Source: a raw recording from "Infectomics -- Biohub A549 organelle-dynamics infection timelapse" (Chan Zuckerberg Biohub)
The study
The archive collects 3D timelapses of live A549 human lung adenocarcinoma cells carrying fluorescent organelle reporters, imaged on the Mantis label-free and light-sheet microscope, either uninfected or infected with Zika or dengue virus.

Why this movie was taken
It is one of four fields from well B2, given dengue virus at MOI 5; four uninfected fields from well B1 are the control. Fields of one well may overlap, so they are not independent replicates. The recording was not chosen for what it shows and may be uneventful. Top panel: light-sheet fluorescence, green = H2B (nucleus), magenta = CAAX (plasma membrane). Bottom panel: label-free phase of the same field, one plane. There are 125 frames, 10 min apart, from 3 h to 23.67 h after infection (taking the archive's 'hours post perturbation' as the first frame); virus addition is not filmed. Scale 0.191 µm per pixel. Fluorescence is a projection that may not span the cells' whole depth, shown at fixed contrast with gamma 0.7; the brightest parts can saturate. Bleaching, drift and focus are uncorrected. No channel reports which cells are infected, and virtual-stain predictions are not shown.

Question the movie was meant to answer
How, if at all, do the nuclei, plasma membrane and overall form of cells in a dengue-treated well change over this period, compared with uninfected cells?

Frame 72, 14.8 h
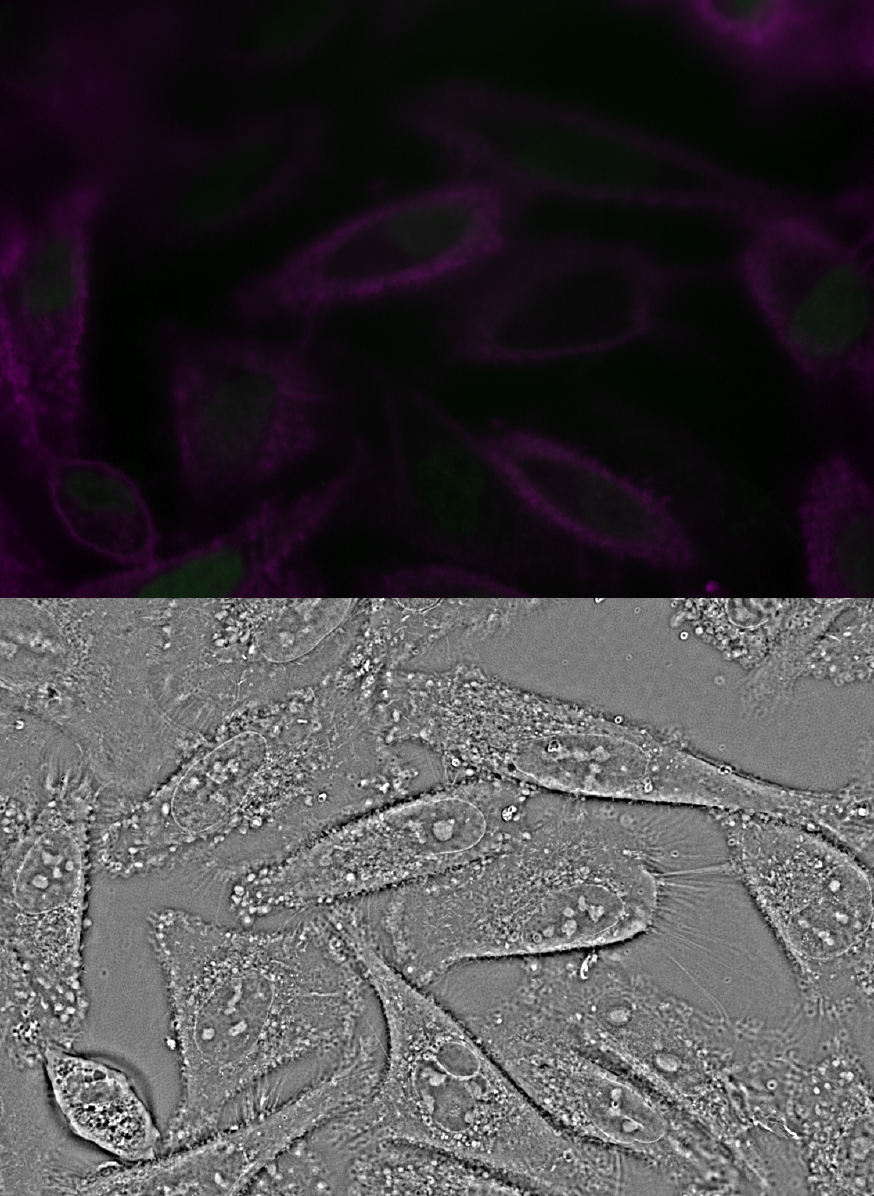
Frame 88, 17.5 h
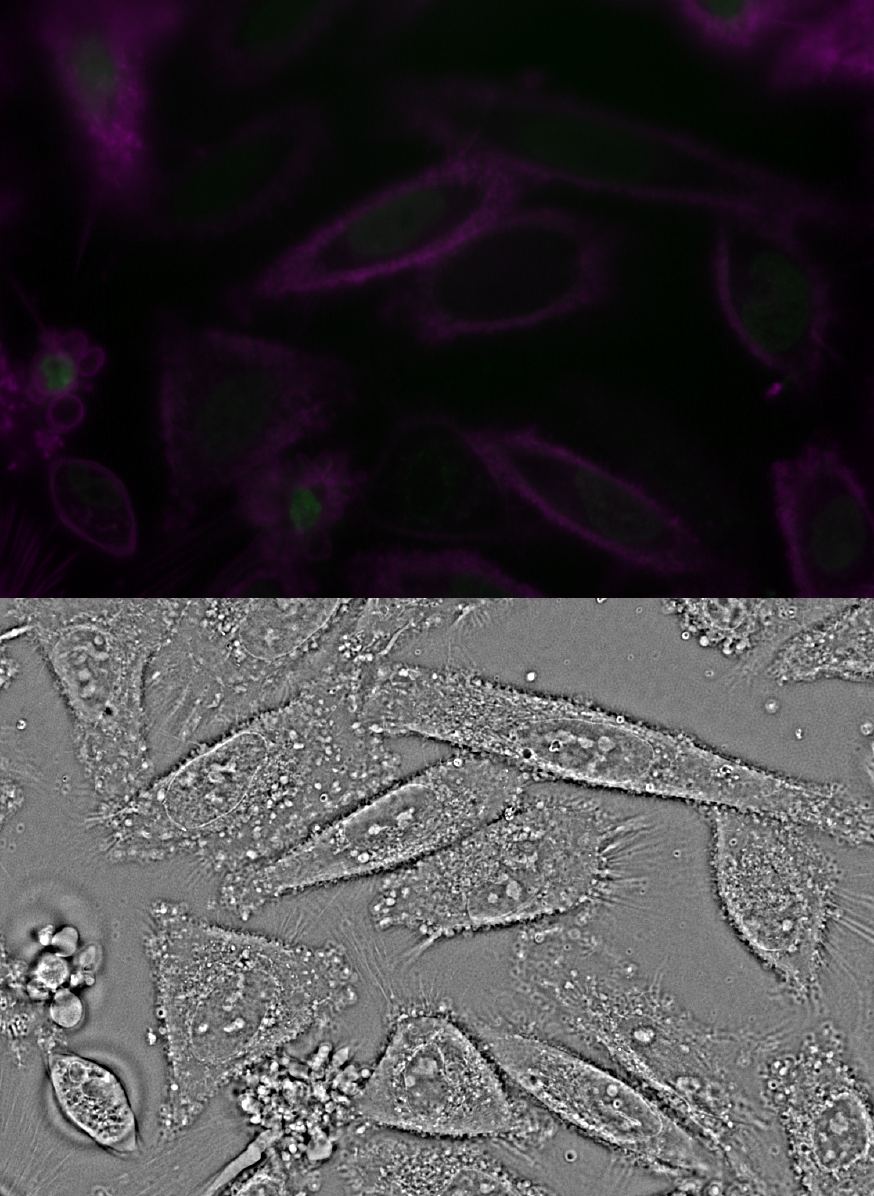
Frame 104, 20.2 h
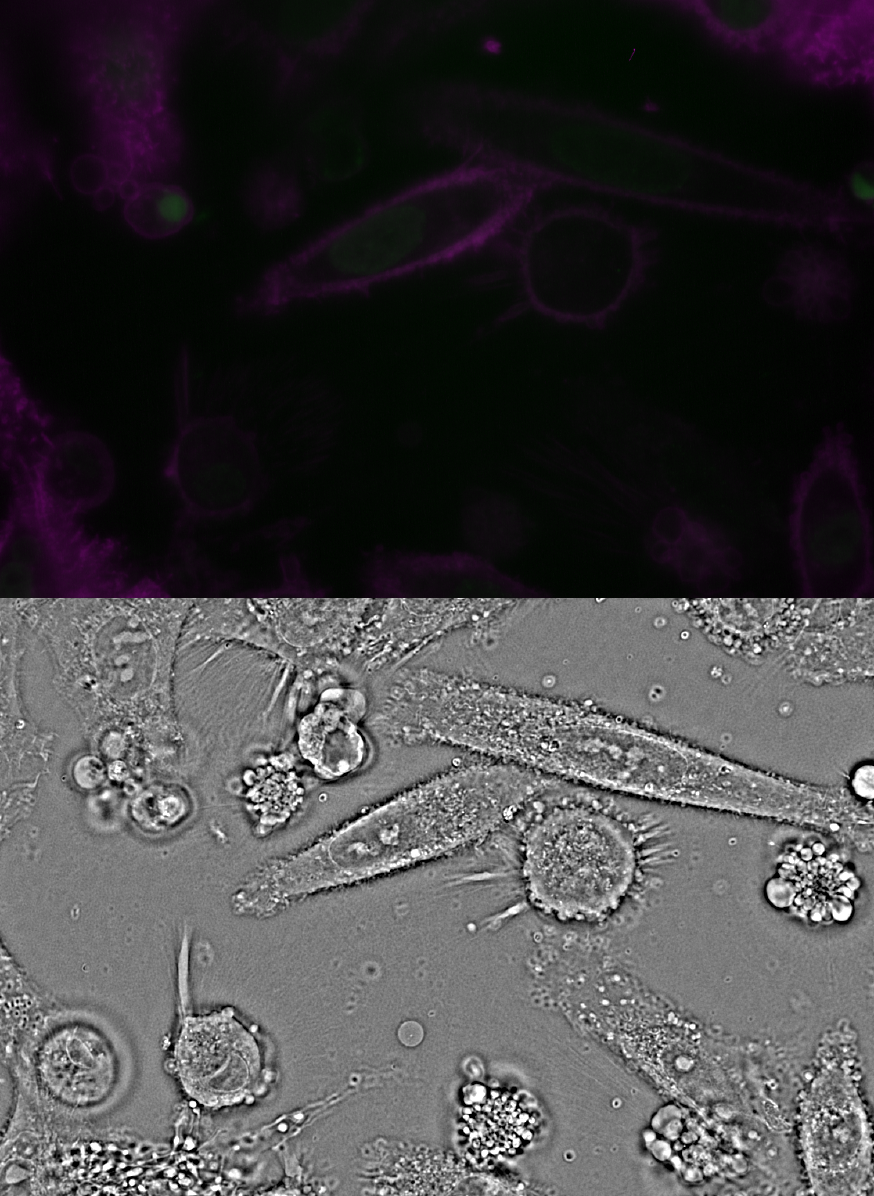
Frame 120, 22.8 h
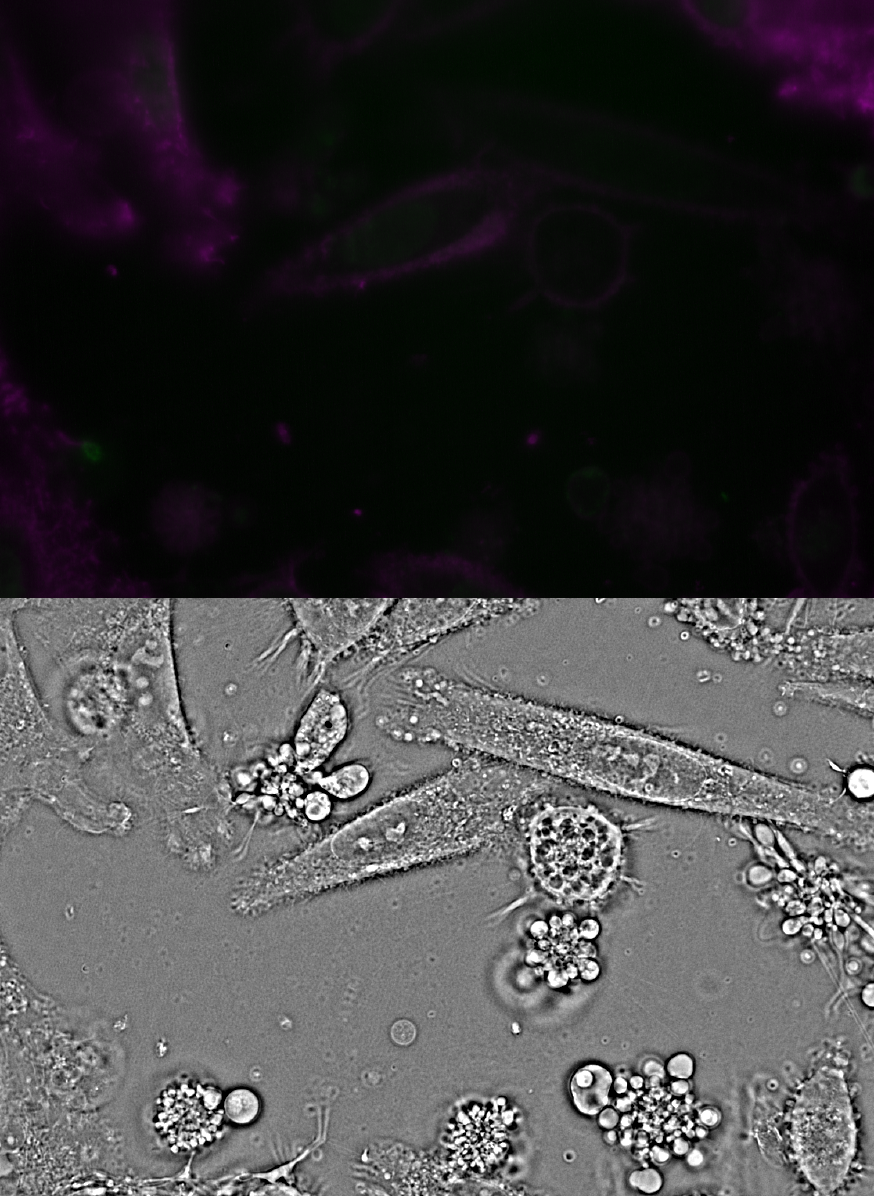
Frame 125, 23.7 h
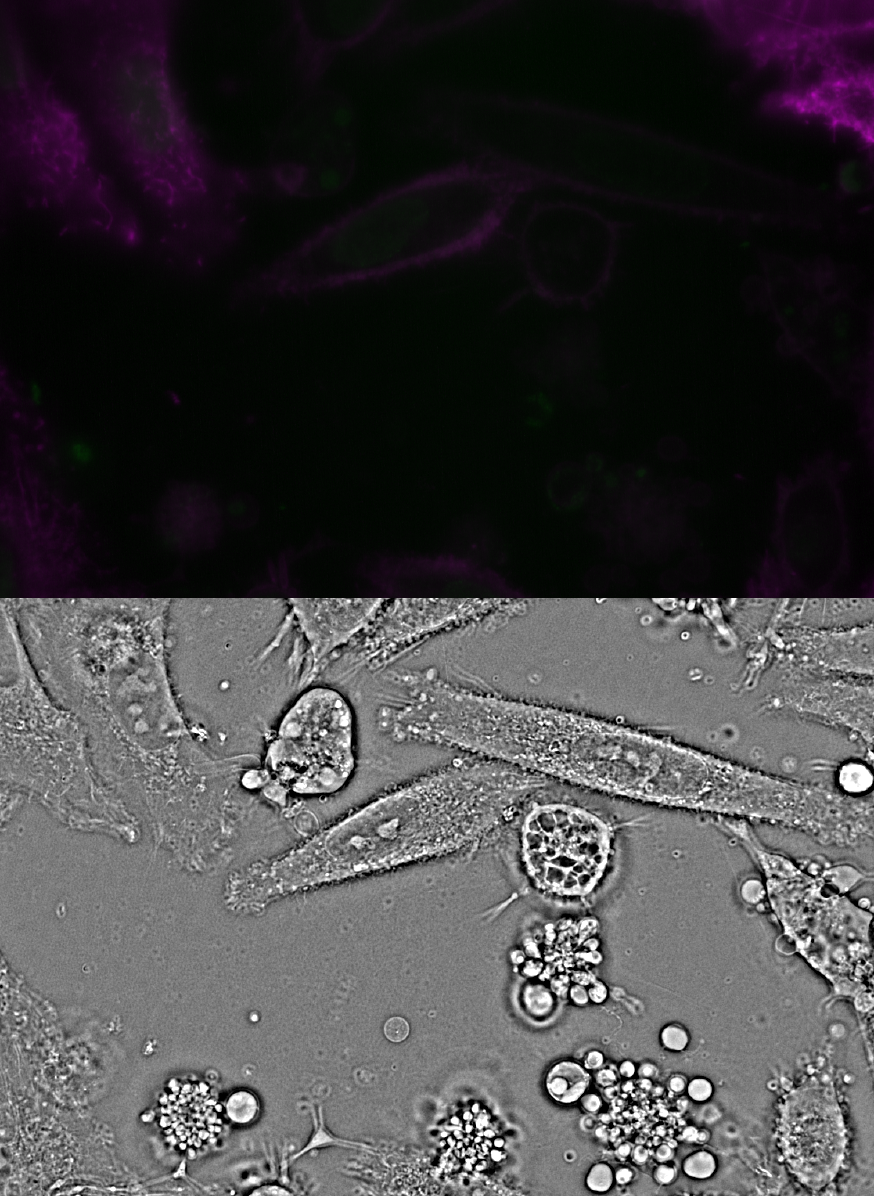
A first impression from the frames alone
Bleb-type collapses cluster in one late window after about 14 h without any. Seen: the notes place the first grape-like collapse at 17.3 h and seven more by 21.8 h. The first two come ten minutes apart in the cells flanking the already compact lower sister. Each passes from attached to blebbed within ten to twenty minutes. Inference: such a late, narrow window suggests a shared timer, such as a cumulative light-dose threshold, medium exhaustion or a synchronous infection stage. The paired start also allows a local signal from a dying neighbour. One field cannot separate these.

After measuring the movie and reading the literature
Sudden late bubbling cell deaths, dengue-treated well only
In three filmed fields of one dengue-treated well I counted 14 attached cells that suddenly collapsed into grape-like clusters of bubbles after about 17 hours (8, 5 and 1 per field), and none in three fields of one untreated well; whether the virus caused this is untested.

The cause cannot be tested here: there is one well per condition, no vehicle control, no infection reporter and no unilluminated well. What follows is about six fields.

The eight collapses in the main field are real. From 17.3 to 21.8 h, attached cells contracted and broke into grape-like clusters within one or two frames. H2B condensed into small bright bodies in the first two; in the other six it could not be read. This looks like apoptosis, without a marker to prove it. Phase is a single plane, so neither projection nor averaging made these shapes.

The timing claim needs trimming. One lower-left cell blebbed and compacted over about 12-14 h. The chance that all eight fall at or after frame 87 is 9e-5 if times are uniform, a post hoc test. Once the phase begins, pairs are no tighter than chance (P = 0.26), and the film ends soon after with few cells left. A late-rising hazard fits better than a narrow window.

The other movies change the reading. A second dengue field has five abrupt collapses, four at 17.2-19.2 h, with some blebbed cells earlier. The third has only one late cluster, plus bleb collapses at about 12.8 and 13.8 h. That makes 14 abrupt late collapses (8, 5, 1) against none in three control fields, which retract, bleb at their rims and round up; one control cell balloons over about 2 h. Very high phase texture peaks at 6.0%, 6.6% and 1.1% of area in dengue and at most 0.7% in controls, but in frames 87-114 the third dengue field (0.105%) lies below one control (0.296%). Lower texture thresholds and raw frame difference do not separate the wells.

A light or medium timer acting alone is therefore unlikely, though slow retraction in both wells suggests a shared stress. Dengue treatment, perhaps sensitising stressed cells, fits better; a plain well difference stays open. A local death signal is not supported: apart from the first pair, near-simultaneous deaths are 80-95 µm apart (Mantel p = 0.79, Knox p = 0.89), with little power.

The record has no paper. The nearest work films Zika-infected A549 cells dying singly while uninfected neighbours mostly survive. Dengue at MOI 5 kills some A549 cells in bulk assays, and a review lists early pro-survival action. What is left as new is only the filmed form and timing in one dengue-treated well.

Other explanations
1) Well effect other than virus (focus, density, temperature, inoculum vehicle), about 25%. For: one well each, and fields in one well disagree in timing. Against: nothing here excludes it.
2) Infection or virus-stock treatment sensitising cells to imaging stress: included in the 60% above and not separable from direct viral killing here. For: retraction and heavy bleaching in both wells.
3) Shared light-dose or medium timer alone, about 8%. For: adhesion loss in both wells. Against: 0 grape collapses in 3 control fields with matching frame timing and similar bleaching. Light dose itself was not measured.
4) Local signal from a dying neighbour, about 5%. For: first pair 10 min and 53 µm apart; B2_001000 Mantel r 0.60, p 0.11. Against: no space-time association in the main field; low power in both.
5) Display, focus, projection or splice artefact, about 2%: single-plane consecutive frames show the collapse.

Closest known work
PMC5850402 (nearest; opened at passages): Zika in A549 with a live infection reporter, MOI 10, death scored by DIC morphology. Same: live single-cell A549 deaths by morphology in a flavivirus culture; >50% of infected cells died within 16 h of reporter translocation and uninfected neighbours mostly lived. Differs: Zika, infection known per cell, longer film.
PMC3817122 (opened at passages): dengue in A549 at MOI 0.5 and 5; sub-G1 16.2% at MOI 5 in the 48 h experiment, with a 16-72 h death time course in its supplement (not seen, so the 17 h onset may not be early). Bulk endpoint, no film.
PMC5618009 (opened at passages): review; its table lists JEV/DENV in cells including A549 as pro-survival (Lee 2005, whose title says apoptosis is blocked early; that paper not opened).
PMC9640912 (opened at passages): live ER reporter in dengue infection, 20 h film; no death timing in the passages read.
PMC11567556 (opened at passages): light-dose-dependent damage in enteroids; notes blebbing as a phototoxicity sign. No virus.
PMC12738901 (abstract only): measures phototoxicity label-free.
Left as new: only the filmed form and timing of collapse in one dengue-treated A549 well, against a slower form in one untreated well.

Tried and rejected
Raw frame difference and SD >45 or >38 areas rise in both wells and do not separate them. At SD >70 the separation is weaker: peaks 8.43, 8.53, 2.14% dengue against 1.88, 0.90, 0.64% control; B2_001001 in frames 87-114 (0.29%) is below all three controls (1.03, 0.35, 0.36%). The control 001000 signal is mainly a granular spindle cell, judged by eye. Automated abrupt-event detection mixed in debris, drifting clusters and edges (41/32/26 dengue, 9/20/23 control); the third dengue field is close to two controls, so it was not used as a death count. Overlap test: no convincing shifted match at frame 61 (peak z <=9.7 against 71.7 for a true overlap); zero-shift peaks at frame 2 occur even between wells, so are fixed pattern; only frames 2 and 61 tested. Neighbour tests negative at n = 8, and at n = 5 in B2_001000 (Mantel r 0.60, p 0.11; Knox 1 against 0.39, p 0.39). My event counts were not blind.

